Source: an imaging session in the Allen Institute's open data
# Slow to join in: somatostatin cells of visual cortex during a first hour with new images

For an hour a mouse watched eight photographs it had never seen, and most of the somatostatin inhibitory cells imaged in its primary visual cortex barely stirred. Then a film came on, and eleven of the thirteen lit up. They had been able to respond strongly, but the photographs had hardly recruited them.

The responses that the photographs did draw were particular in three ways. They grew over the first half hour and, most clearly in two cells, over the first few repeats of a picture. They were selective, usually for one or two images. And in the two strongest cells, a shift of the eye could reverse which of two images won. One further cell lived by opposite rules. It burst when the screen was empty, as the pupil began to widen, and often just before the mouse licked unprompted.

## The circuit and the experiment

Somatostatin (Sst) cells collect excitation from nearby pyramidal neurons and return inhibition, largely onto their dendrites. Other work shows that their excitatory synapses strengthen during a train of spikes (Grier et al., 2023), and that they favour large stimuli (Dipoppa et al., 2018) and high contrast. They and a second inhibitory class, the VIP cells, suppress each other (Millman et al., 2020). Sst cells are therefore thought to brake the cortex when its activity is strong and sustained.

The cells here lay in one plane 275 micrometres deep, around the lower part of layer 2/3, in a male mouse about six months old. A calcium indicator reported their activity, and wholly silent cells would have been missed. Responses are given as the percentage rise in fluorescence, with the glow of the surrounding tissue removed. These percentages understate the true change, especially in dim cells.

The mouse had learned, on other pictures, to lick for water when a repeating image changed. Each image flashed for a quarter of a second every three quarters of a second, and occasionally a flash was left out. Five minutes of grey screen came before and after the task. A 30-second film, shown ten times, closed the session. It routinely ends these recordings, so the mouse had very probably seen it before.

For 35 minutes the mouse worked eagerly but impulsively. It caught 64 of 77 changes and also licked at 5 of 12 sham changes. Then it all but stopped, catching 4 of the remaining 146. It ran only about 4% of the time, so this is the cortex of a mostly still animal.

## 1. A film recruits cells that new photographs leave almost silent

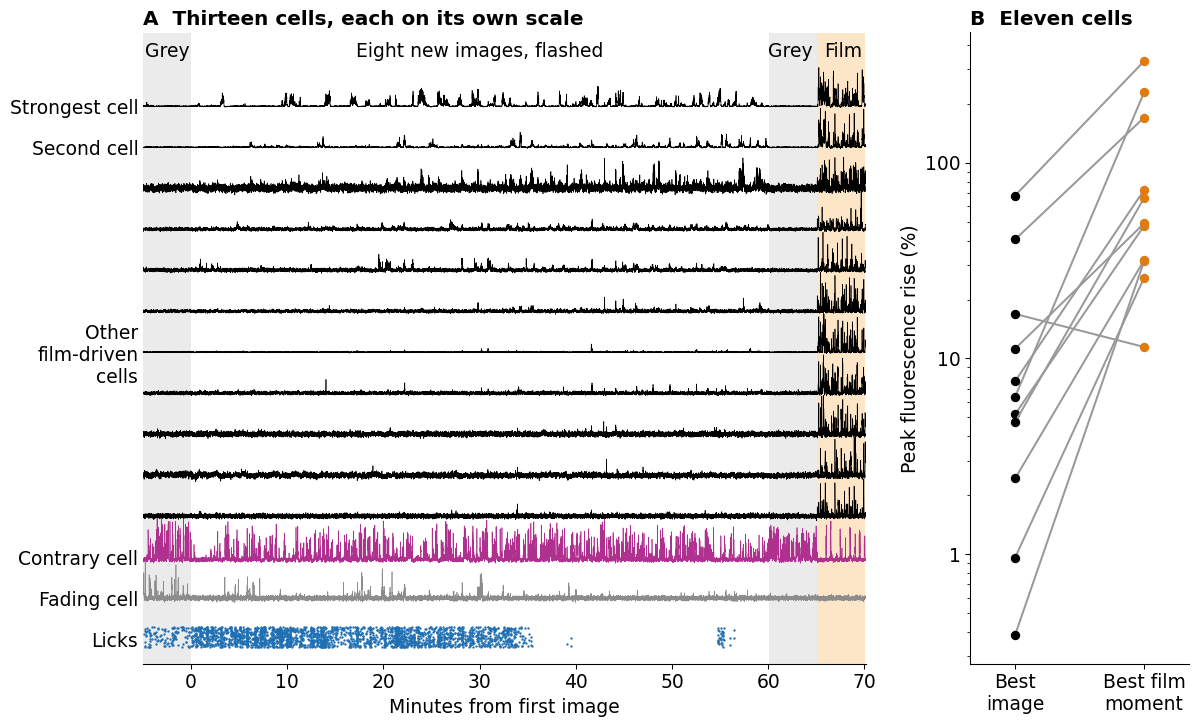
Eleven cells were nearly silent on the grey screen, and all eleven followed the film. Each repeated its own pattern from showing to showing, with correlations of 0.40 to 0.67. Showings shifted in time never reached more than 0.22.

The typical cell peaked at 49% at its best moment of the film, with that moment chosen on separate showings. It peaked at about 6% for its best photograph, even late in the task when image responses were largest. Ten of the eleven peaked at least four times higher in the film, and the median ratio was about nine. For average levels it was about four. One cell that reached 6% for its best photograph reached about 230% in the film. Three cells averaged about 1% or less for every photograph, yet gave film peaks of 26 to 32%.

Arousal is an unlikely explanation. The mouse ran little in either period, and its pupil was only about 5% wider during the film than at the end of the task. Nor had the cells simply come into focus, since they stayed quiet on the grey screen until the film began.

One likely reason is that a moving scene keeps pyramidal cells firing long enough for their synapses onto Sst cells to strengthen, while a brief flash does not. Long stimulation was not always needed, however. Two cells rose by about 30% within half a second of the film's first frame, several times their average for any photograph. Novelty may widen the gap, because the film was probably familiar, and in this task new images drive VIP cells (Garrett et al., 2020), which would hold Sst cells down. This session cannot separate these ideas. The film differed in motion and duration and offered many more scenes, calcium accumulates during continuous activity, and no familiar photographs were shown.

## 2. Image responses are selective, and only partly shared

Eight cells responded clearly to at least one photograph, averaging 2.5% or more. Their signals began to rise 100 to 160 milliseconds after the image appeared and peaked near 300 milliseconds. Each responded at more than half its maximum to only one, two or three of the eight images. These preferences held between alternate runs of flashes, with correlations of 0.75 to 0.98.

One cell, called the strongest cell here, averaged 38% and 36% for its two best images and under 1% for its worst. A second cell averaged about 15% for two different images. Together they supplied about two thirds of the summed image signal of the eleven. They were also among the brightest cells, and their share fell to about half once brightness was allowed for.

One photograph was among the favourites of six of the eight cells. Overall, though, preferences correlated only weakly, at a median of 0.21 between pairs, so these neighbours were not all reporting one measure of local activity. A possible mechanism is a high threshold. If each cell pools somewhat different inputs and sits far below firing, only its best one or two images will break through. Stronger drive should expose more of what they share. Their film responses were more alike, at 0.44, although eight pictures are too few to make that difference secure.

## 3. A shift of the eye can reverse a cell's preference

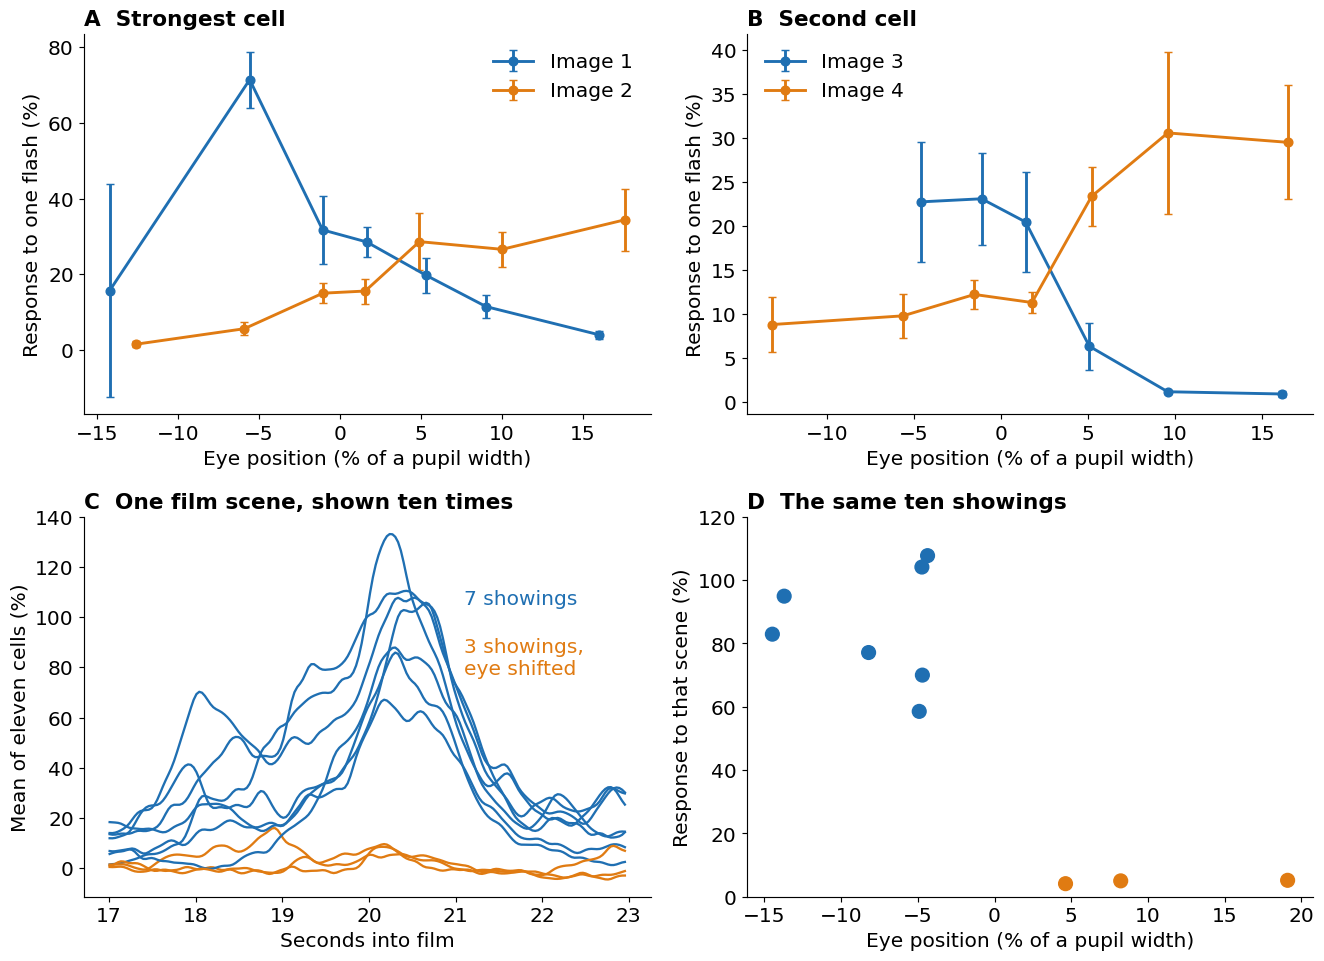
The eye made occasional sideways jumps and drifted slowly between them. Its position mattered a great deal. At the best eye position for one image, the strongest cell gave 71% to that image and 6% to another. With the eye displaced by about a fifth of a pupil's width, the same images gave 8% and 31%. The second cell reversed too, from 23% and 10% for its own pair of images to 1% and 30%. A general change in arousal would not be expected to raise one response while lowering another in the same cell.

The film supplied a striking case. A scene about 20 seconds in drove the eleven cells to an average of 85% on seven showings, and to only 5% on the other three. Those three were exactly the showings on which the eye lay furthest to one side. The eye was open each time, the mouse was still, and pupil sizes overlapped. One cell even responded more on the three failed showings, 18% against 6%. This scene, like the image pairs, was picked after the fact, and across the rest of the film the influence of gaze was much weaker.

The effect extends beyond these examples but has limits. Eye position predicted responses better than chance in 12 of the 20 responsive pairings of cell and image. In the six strongest pairings it accounted for an average of 11% of the flash-to-flash variation in held-out trials, where pupil size accounted for none. When the eye jumped while the image stayed the same, responses tended to move as predicted (correlation 0.48 over 59 jumps), though predicted rises were more dependable than predicted falls. Most of the variation remains unexplained.

The simplest mechanism is that the eye slides a different patch of the picture over the cell's receptive field, and a steep threshold magnifies the difference. This needs no sensitivity to fine detail. The shift was about the size of one ordinary jump, which in other head-fixed mice spans roughly 12 degrees (Meyer et al., 2020). A cell's favourite image is then partly a fact about where the mouse is looking.

## 4. The two strongest cells answer repetition more than change

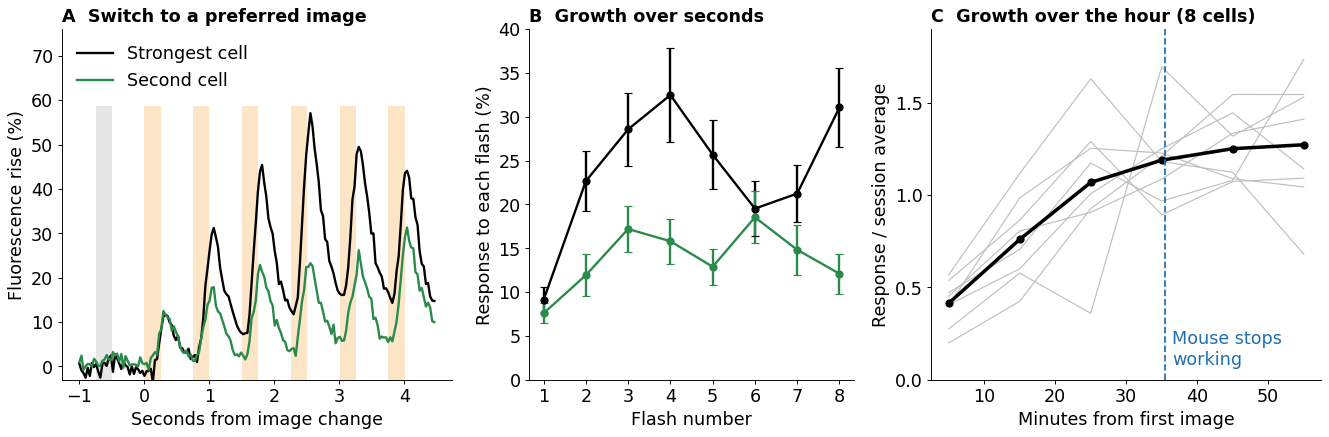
The change of image is what earns water, but it was not what drove these two cells best. When one of its three best images replaced an ineffective one, the strongest cell gave 9% on the first flash, 23% on the second, and an average of 26% on the fourth to eighth. The second cell went from 8% to 15%. Each figure rests on 61 switches and counts only the rise above the level just before each flash. The growth was complete in about two seconds. It persisted when the eye held steady and when the mouse did not lick.

The other six responsive cells showed no convincing growth one by one. Pooled over all image changes, however, their first response was about two thirds of their later ones.

In the strongest cell the build-up carried over between pictures. When one preferred image replaced another, the very first flash already gave 25%. What accumulates therefore seems tied to the recent activity of the cell or its inputs, more than to recognition of one picture. The second cell showed little of this carry-over.

The indicator itself could exaggerate the effect, because it responds more steeply when calcium is already raised. Omitted flashes argue against that being the whole story. After an omission the strongest cell's leftover signal had fallen from 20% to 6%, yet its next response was nearly intact, 19% against 23%.

Strengthening synapses are one candidate mechanism, although they would have to bridge half-second gaps. Another is that VIP inhibition is greatest at the change and then fades, which fits the carry-over less well. Either way, a picture's first flash drew about half as much from the eleven cells as its repeats. This was a clear dip below the preceding flashes only after the mouse had quit.

## 5. Image responses grow over half an hour, partly because the eye moves

All eight responsive cells grew more responsive during the task. Their responses in the last twenty minutes were 3.1 times (95% interval 2.3 to 5.4) those in the first ten, which held only 20 runs of flashes. Nearly all of this happened while the mouse was still working, with the ratio reaching 2.8 by minutes 20 to 35. When the mouse gave up, responses did not detectably change, at 1.03 times their previous size (interval 0.7 to 1.4). Quitting does not explain the rise.

Other things do explain part of it. The eye sat off to one side early on, and the pupil widened through the hour. Among flashes with similar eye position the growth was 2.2-fold. With pupil size matched as well, it was 1.8-fold (interval 1.1 to 3.5). Allowing further for resting brightness, or for how long an image had been repeating, left about 1.7-fold, with an interval that just included no change.

The tissue also drifted, and some cells brightened while others dimmed. Drift cannot be the main cause in the strongest cell, whose resting brightness changed by 4% while its response grew 2.4-fold. At matched eye position and pupil size, however, its growth was only about 1.3-fold.

In other work, Sst cells in layer 4 of visual cortex became more active as a pattern grew familiar over days (Hayden et al., 2021). The growth that remains here may be the first half hour of that process, with inhibition gathering around pictures as they lose their novelty. That is a guess, since a slow change in the animal's state could look the same. The film response did not grow in this way, and was largest on its first two showings.

## 6. One cell is released when the picture goes away

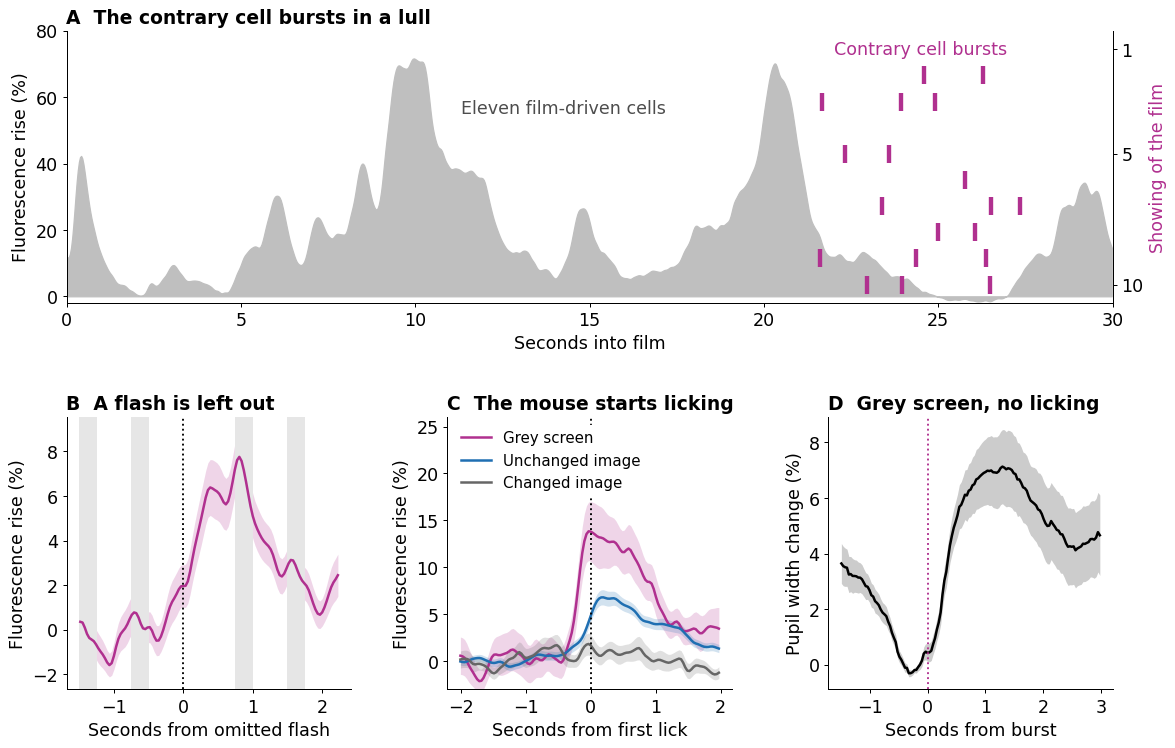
The contrary cell fired large, distinct bursts, typically rises of about 34%. It produced 13 and 16 a minute during the two grey periods, 10 a minute during the task, and 4 a minute during the film. The start of the task nearly shut it off. It gave 27 bursts in the two minutes before the first image and one in the two minutes after, then recovered by the fourth minute.

All 19 of its bursts during the film fell within the same six seconds of the clip, spread over eight showings. This was the longest lull in the activity of the other eleven cells, and apparently a dim stretch of the film.

It was also the only cell clearly excited when a flash was left out. It burst on 25% of 163 omissions, against 11% of ordinary flashes. That might look like a signal of violated expectation. But an equal stretch of plain grey screen held a burst 16 to 20% of the time, not reliably less than an omission. The cell may simply be returning to what it does when nothing is shown.

The likely mechanism is a standing drive that visual input holds in check through inhibition. The neighbouring Sst cells are possible sources, but they cannot be the full account. An earlier, shorter lull in their film response released no bursts, and they were at their weakest in the first minutes of the task, when this cell was most suppressed. Vision was not purely suppressive either, since two of the photographs prompted a quick burst on 8 to 9% of flashes.

## 7. The same cell marks small arousals and unprompted licks

During the opening grey screen the mouse sometimes licked with nothing to prompt it. The contrary cell burst in the half second before 15 of these 42 bouts, or 36%, against 11% expected by chance. It typically led the tongue by about 0.2 seconds. No other cell showed a comparable rise.

The link held during the task for mistaken licks at an unchanged image. A burst fell within half a second of 29% of 369 such bouts, against 15% by chance, now centred on the first lick. Licks that followed a real change had no such link, at 14% against 15%. Those licks moved the brain just as much, which argues against both a movement artefact and a simple command to lick.

The pupil suggests what the cell is following. In the final grey period the mouse never licked, yet the pupil widened after 82% of 65 well-separated bursts, where chance was 50%. It grew by about 7% on average within a second, starting almost together with the burst. The same coupling appeared during the task, both before and after the mouse quit. The cell did not simply track high arousal, however. Its bursts tended to come at the end of a constriction, and during running they fell from 10 to fewer than 4 a minute. After licks at a real change, the pupil widened by 13% without extra bursts.

A reasonable guess is that the cell receives a brief signal, neuromodulatory or tied to a small unmeasured movement, whenever the resting animal stirs. Sometimes that stirring ends in a lick, and strong visual input can veto the burst. The image responses of the ordinary cells, by contrast, did not detectably predict mistaken licks. Nor did they separate hits from misses, although the working period offered only 13 misses.

The contrary cell's identity is uncertain, and it was faint and diffuse, perhaps partly out of focus. VIP cells are also active in blanks, but mainly among familiar images (Garrett et al., 2020). This mouse line labels a few non-Sst cells, though the documented strays are fast-spiking parvalbumin cells (Hu et al., 2013). It could be an unusual Sst subtype or a stray.

The thirteenth cell was occasionally active on the first grey screen, responded just after one photograph disappeared, and ignored the film. It dimmed and fell nearly silent late in the session, so it may have drifted out of focus.

## What this suggests about the circuit

In this one patch of one mouse, Sst cells were weakly engaged by brief new pictures and strongly engaged by a continuous film. Their image responses depended on which picture was shown, where it fell on the eye, and whether it had just arrived. Their average size changed little when the mouse stopped working.

If these cells inhibit dendrites as Sst cells usually do, they would restrain pyramidal neurons less on a picture's first flash than on its repeats, and perhaps less while it is unfamiliar. That would be useful for detecting and learning new things. It remains an inference, because neither pyramidal nor VIP cells were recorded. The contrary cell adds a caution that one genetic label can include a neuron most active on the blank screen that leaves the others silent.

